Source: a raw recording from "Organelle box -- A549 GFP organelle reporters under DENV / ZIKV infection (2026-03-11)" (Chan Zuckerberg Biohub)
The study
Live A549 human lung adenocarcinoma cells, each well carrying one GFP-tagged organelle marker, are imaged in 3D on a spinning-disk confocal, either uninfected or after Dengue or Zika virus is added. For this marker the archive holds 9 Zika fields (well D6), 9 Dengue fields (C6) and 17 uninfected fields (A6, B6).

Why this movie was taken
It is one field of many in a systematic collection, not chosen for what it shows, and may be uneventful. It is from Zika well D6. Left panel: GFP-tagged GOLGA2, a Golgi marker, as a maximum projection that may not span the cells' whole depth (gamma 0.7; brightest parts can saturate). Right panel: label-free phase of the same field, one plane. 0.353 µm per pixel. There are only 4 frames, at 0, 6, 12 and 18 h after the first; filming began a few hours after virus was added, dose not given. No channel reports which cells are infected. Cells can move, divide or detach unseen between frames. Bleaching, drift and focus are uncorrected. Fields of one well may overlap and are not independent replicates.

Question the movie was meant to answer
Do the distribution and brightness of the Golgi marker, and the shape and number of the cells, change over 18 h in a Zika-exposed well, and how does this compare with uninfected and Dengue fields?

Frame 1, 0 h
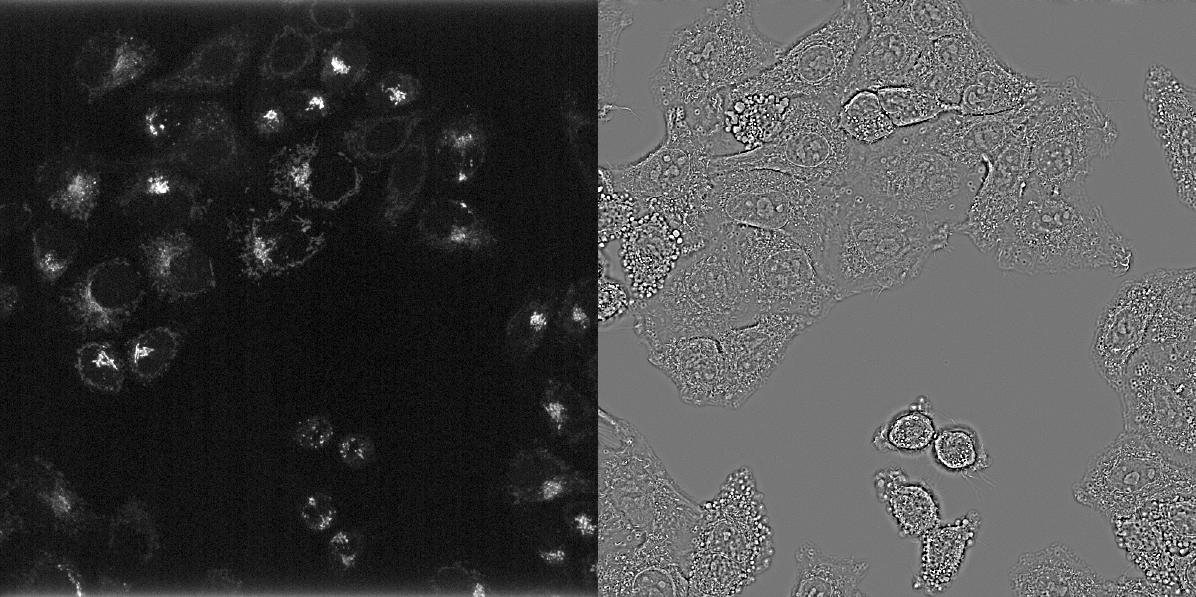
These A549 cells, an epithelial line from human lung adenocarcinoma, form spread islands with cell-free gaps between them. GOLGA2 (GM130) is a matrix protein on the cis-Golgi face, where it helps tether vesicles arriving from the ER and link stacks into a ribbon, usually beside the nucleus near the centrosome. In other work, flaviviruses such as Zika replicate on remodelled ER and bud into it, and their particles then mature through the Golgi. The experiment asks whether Golgi organisation, and then the cells themselves, give way as infection proceeds.

A few hours after virus addition, most flat cells look intact, and many hold one compact juxtanuclear Golgi. Marker level and pattern already vary: some cells are nearly dark, while others add dim perinuclear rims or thread-like networks, perhaps tagged protein outside the Golgi or autofluorescence from mitochondria. Two pairs of small, rounded cells in the gap carry scattered GOLGA2 spots; they may be daughters rebuilding a Golgi dispersed in mitosis, or poorly attached or stressed cells. A few cells at the island's edge and within it are packed with vesicle-like granules, suggesting stress. With infection unmarked, none of this can be assigned to Zika; it is the baseline.

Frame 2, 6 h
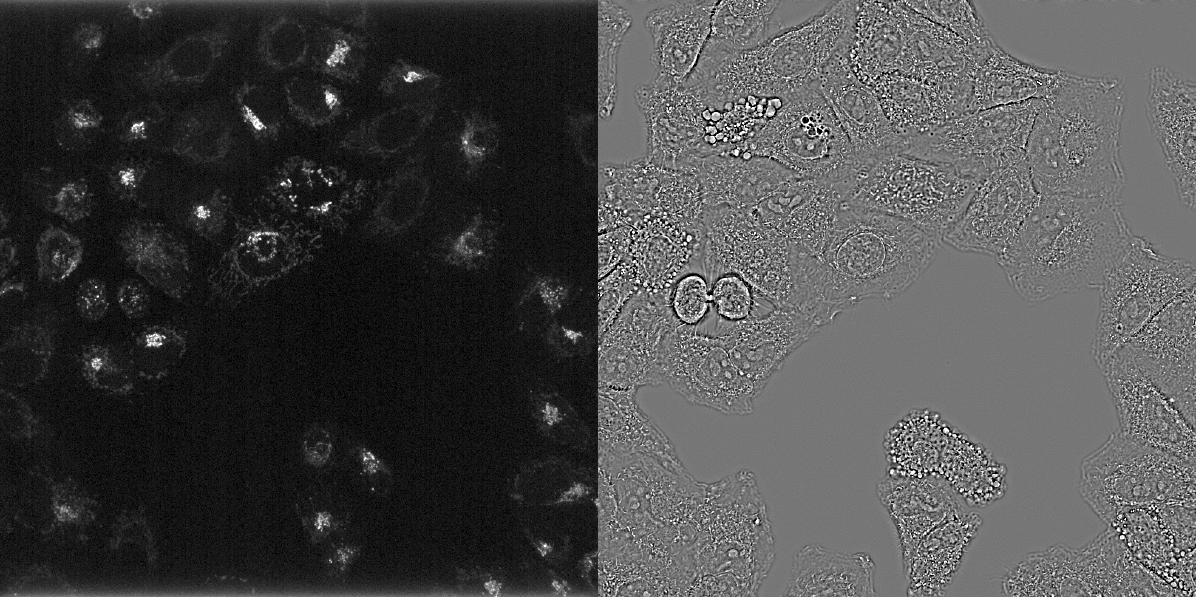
The population is still growing and spreading. Within the island, two rounded cells joined by a thin bridge are finishing cytokinesis, and both carry scattered GOLGA2 spots, as expected when mitosis has dispersed the Golgi and reassembly is incomplete. Both pairs in the gap have spread; the lower one now has compact juxtanuclear Golgi, which favours the earlier reading of daughters rebuilding the organelle over failing cells. The upper pair is packed with granules, however, and one member keeps only a dim perinuclear ring. Spreading cells have also joined the upper and right-hand islands.

Most bright Golgi remain compact. Of two neighbouring cells with thread-like signal, probably the same two as before, one now has GOLGA2 clusters spaced around its nucleus. The other has a small Golgi ring lying over a round, sharply bounded nucleus about 16 µm wide, whose distinct nucleoli have given way to a mottled texture. That looks like late G2 or prophase, when cells unlink the Golgi ribbon into stacks before mitosis [PMC9263219], so approaching division is a better guess than Zika for this cell and possible for its neighbour. Granularity moves both ways: a cell in the upper island has larger vacuoles, while the granular lower-left cell appears smoother and flatter, so it need not mean progressive damage.

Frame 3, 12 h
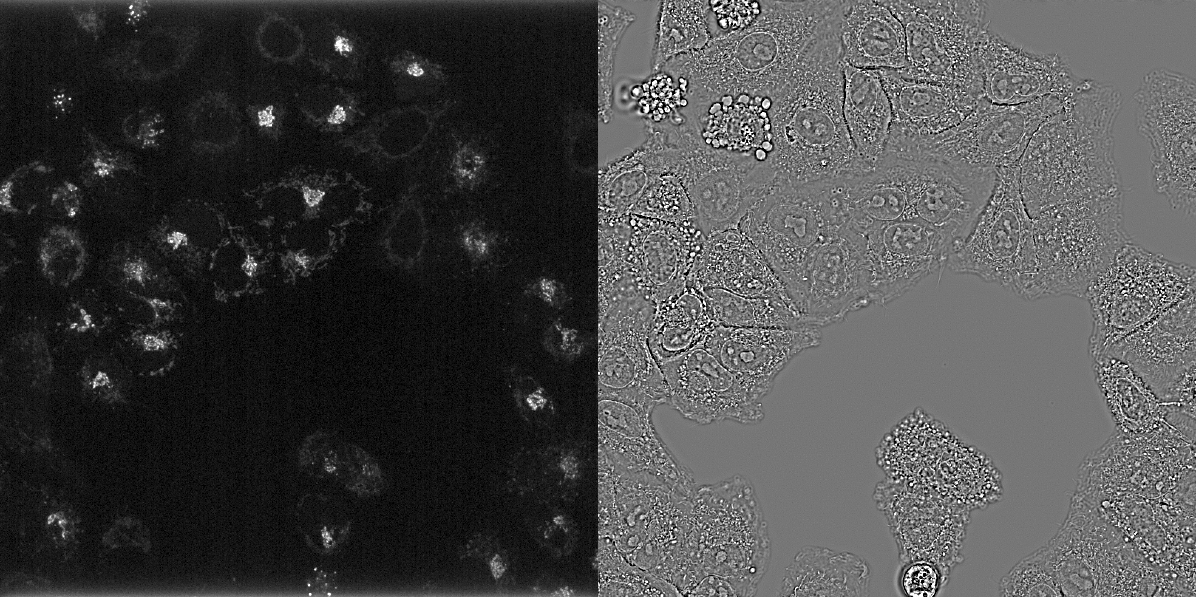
Most of the island's cells keep an organised Golgi, and some have probably divided since 6 h. The daughters seen finishing cytokinesis have probably flattened into the neighbouring small, sharply outlined cells, where GOLGA2 has gathered into coarse juxtanuclear clusters. Where two thread-bearing cells had clustered and ring-like Golgi, four nuclei with clear nucleoli now share three compact Golgi. Both cells have therefore probably been through mitosis; two nuclei flank one Golgi with no clear border between them, so they are a binucleate cell or closely apposed sisters. That fits the prophase-like nucleus seen earlier better than progressive Zika-driven fragmentation, though movement keeps identities uncertain.

A minority is failing. Two cells at the island's upper left are rounded and blebbed with scattered GOLGA2 spots, suggesting death, and the vacuolated cell nearby has contracted within a rim of large vesicles or blebs, its Golgi loosened. A vesicle-laden cell at the island's left side stays spread, yet its Golgi cluster has dissolved into a dim perinuclear band. In the gap the granular pair has traded states: the brighter member's cluster has faded to diffuse signal, while its partner has gathered a small one. Below them only one of the lower pair is still spread; the rounded cell touching it, with dispersed spots, is probably the other, entering mitosis or dying. Infection, crowding or other stress could explain these losses.

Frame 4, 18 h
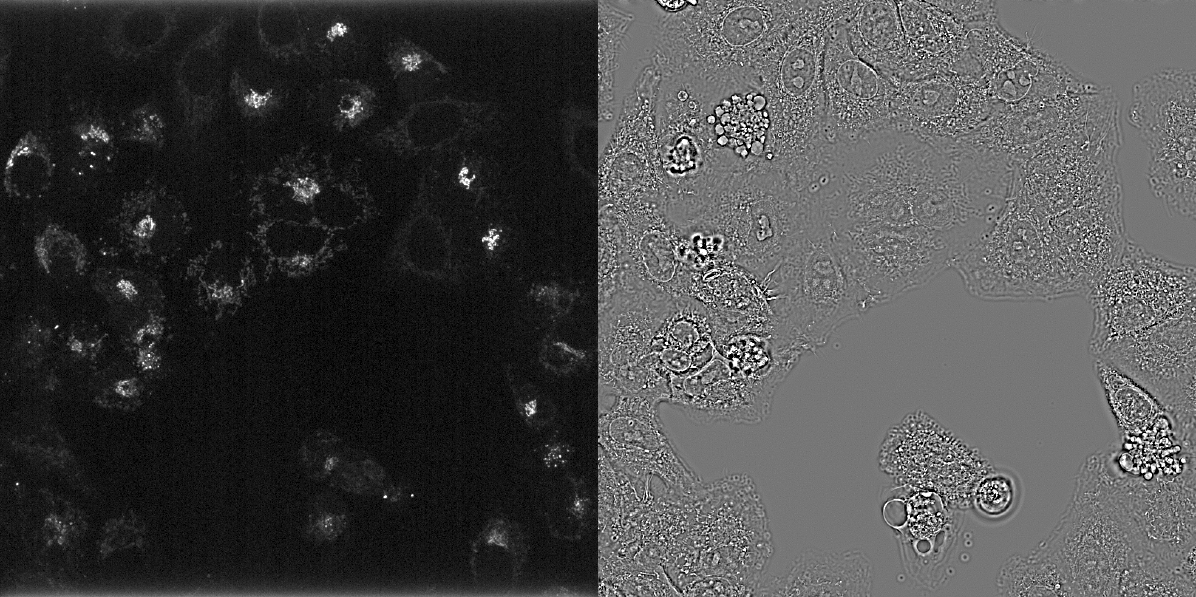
Cell loss has become conspicuous in parts of this field, although many flat cells keep an organised Golgi. About six bodies are now blebbed or shrunken, against two at 12 h. Those in the upper-left island are probably the blebbed cells seen before, now with few GOLGA2 spots; new ones appear lower in that island and in the right-hand island, with spots or broken clumps. In the gap, the lower spread cell has contracted with large clear blebs, and its compact Golgi is now dim and diffuse. Its earlier Golgi recovery therefore did not predict survival. The rounded cell beside the granular pair, with only a few spots, may be the one seen below at 12 h, some 40 µm away, which would favour dying over dividing.

Meanwhile, two flat neighbours in the upper island have gathered loose Golgi into bright clusters, the signal's radial spread falling from about 5 to 3 µm. Thread-bearing cells stay spread, though one Golgi has loosened, so threads alone do not mark death. Golgi scattering often accompanies collapse, but not always: the vesicle-laden cell at the island's left side has lost its vesicles and flattened while its Golgi remains a dim perinuclear band. Zika-induced death is plausible, since no such bodies appear in three uninfected fields, but those are other wells and infection is unmarked.

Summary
The cis-Golgi that GOLGA2 marks is dynamic: cells gather it into a compact juxtanuclear body, disperse it to divide and often lose its order as they collapse. At 0 h most flat cells looked intact, though marker level varied and a few cells were already granular. By 6 h the population was still dividing and spreading. Two daughters joined by a bridge had scattered Golgi spots, a thread-bearing neighbour had a prophase-like nucleus, and the lower pair in the gap had spread and made compact Golgi. By 12 h the bridge daughters had probably settled with coarse juxtanuclear clusters, and the two thread-bearing cells had become four nuclei with three Golgi. Two blebbed cells with scattered spots had appeared in the upper-left island. By 18 h about six blebbed or shrunken bodies lay in that island, the right-hand island and the gap, where a spread cell contracted and its Golgi dimmed. Most flat cells still kept an organised Golgi, so failure was local, without synchronous Golgi breakdown. Whether it was viral is unknown.

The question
Partly answered. Golgi distribution changed cell by cell: it scattered in dividing (6 h) and collapsing cells (12 and 18 h), regathered in probable daughters (12 h), tightened in two flat cells (18 h) and stayed dispersed in one cell that flattened. Marker signal per cell-covered area fell by about 21% over 18 h. It also fell by 7 to 20% in three uninfected fields, 11% in a second Zika field and 24% in a Dengue field, so bleaching or focus could explain most of it. Cells covered about 60% of this field at 0 h and 70% from 12 h; uninfected fields kept expanding, to 71 to 83%. Blebbed or shrunken bodies rose from none to about six here, reached one in the second Zika field and about five in the Dengue field, and were absent from all three uninfected fields. This suggests more death in virus-exposed wells, with no Golgi change specific to Zika: perinuclear clusters, dim rims and granular cells occur without virus. Few fields, one well per virus and unmarked infection keep it provisional. Cells were not counted, so net number is unresolved. In other work, impedance of Zika-infected A549 cells fell from about 24 h after infection as cells rounded [PMC9431523], whereas low doses of another strain left wild-type A549 confluency unchanged at six days [PMC7349056]. In other cell types Zika spread GM130 through the cytoplasm by 48 h [PMC8648732], later than this movie probably reaches.

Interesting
1. Two vesicle-filled cells in the upper island took opposite paths. One enlarged its vacuoles by 6 h and contracted by 12 h, keeping some loosened Golgi signal. The other, at the island's left side, cleared its vesicles and flattened by 18 h, yet its Golgi cluster spread into a dim perinuclear band. Vesicles therefore do not fix a cell's fate, and Golgi scattering does not require collapse. Zika causes ER-derived vacuoles in some other cells [PMC6971992], but both cells were granular at 0 h and granular cells occur uninfected. Confidence is moderate for the sequences, low for cause. Test with ER and death reporters, viral staining and uninfected wells.

2. The two thread-bearing cells probably both passed through mitosis between 6 and 12 h, one leaving two nuclei around a single Golgi. This could be failed cytokinesis or closely apposed sisters; binucleate cells also occur in uninfected fields. Daughters keep the threads, which may be mitochondrial autofluorescence or mislocalised tag. Confidence is moderate for division, low for binucleation. Test with faster imaging, DNA and membrane labels, a mitochondrial dye and untagged cells.

3. Two flat neighbours at the upper island's right side tightened loose Golgi together between 12 and 18 h, without rounding in these frames. At 0 h each had its Golgi in two parts, with the small parts facing each other, so they may be sisters sharing a cell-cycle phase; centrosome-directed gathering or an infection response is also possible. Confidence is high for compaction, though focus could contribute, and low for kinship. Test with faster 3D imaging, cell-cycle and centrosome markers, and an infection reporter.

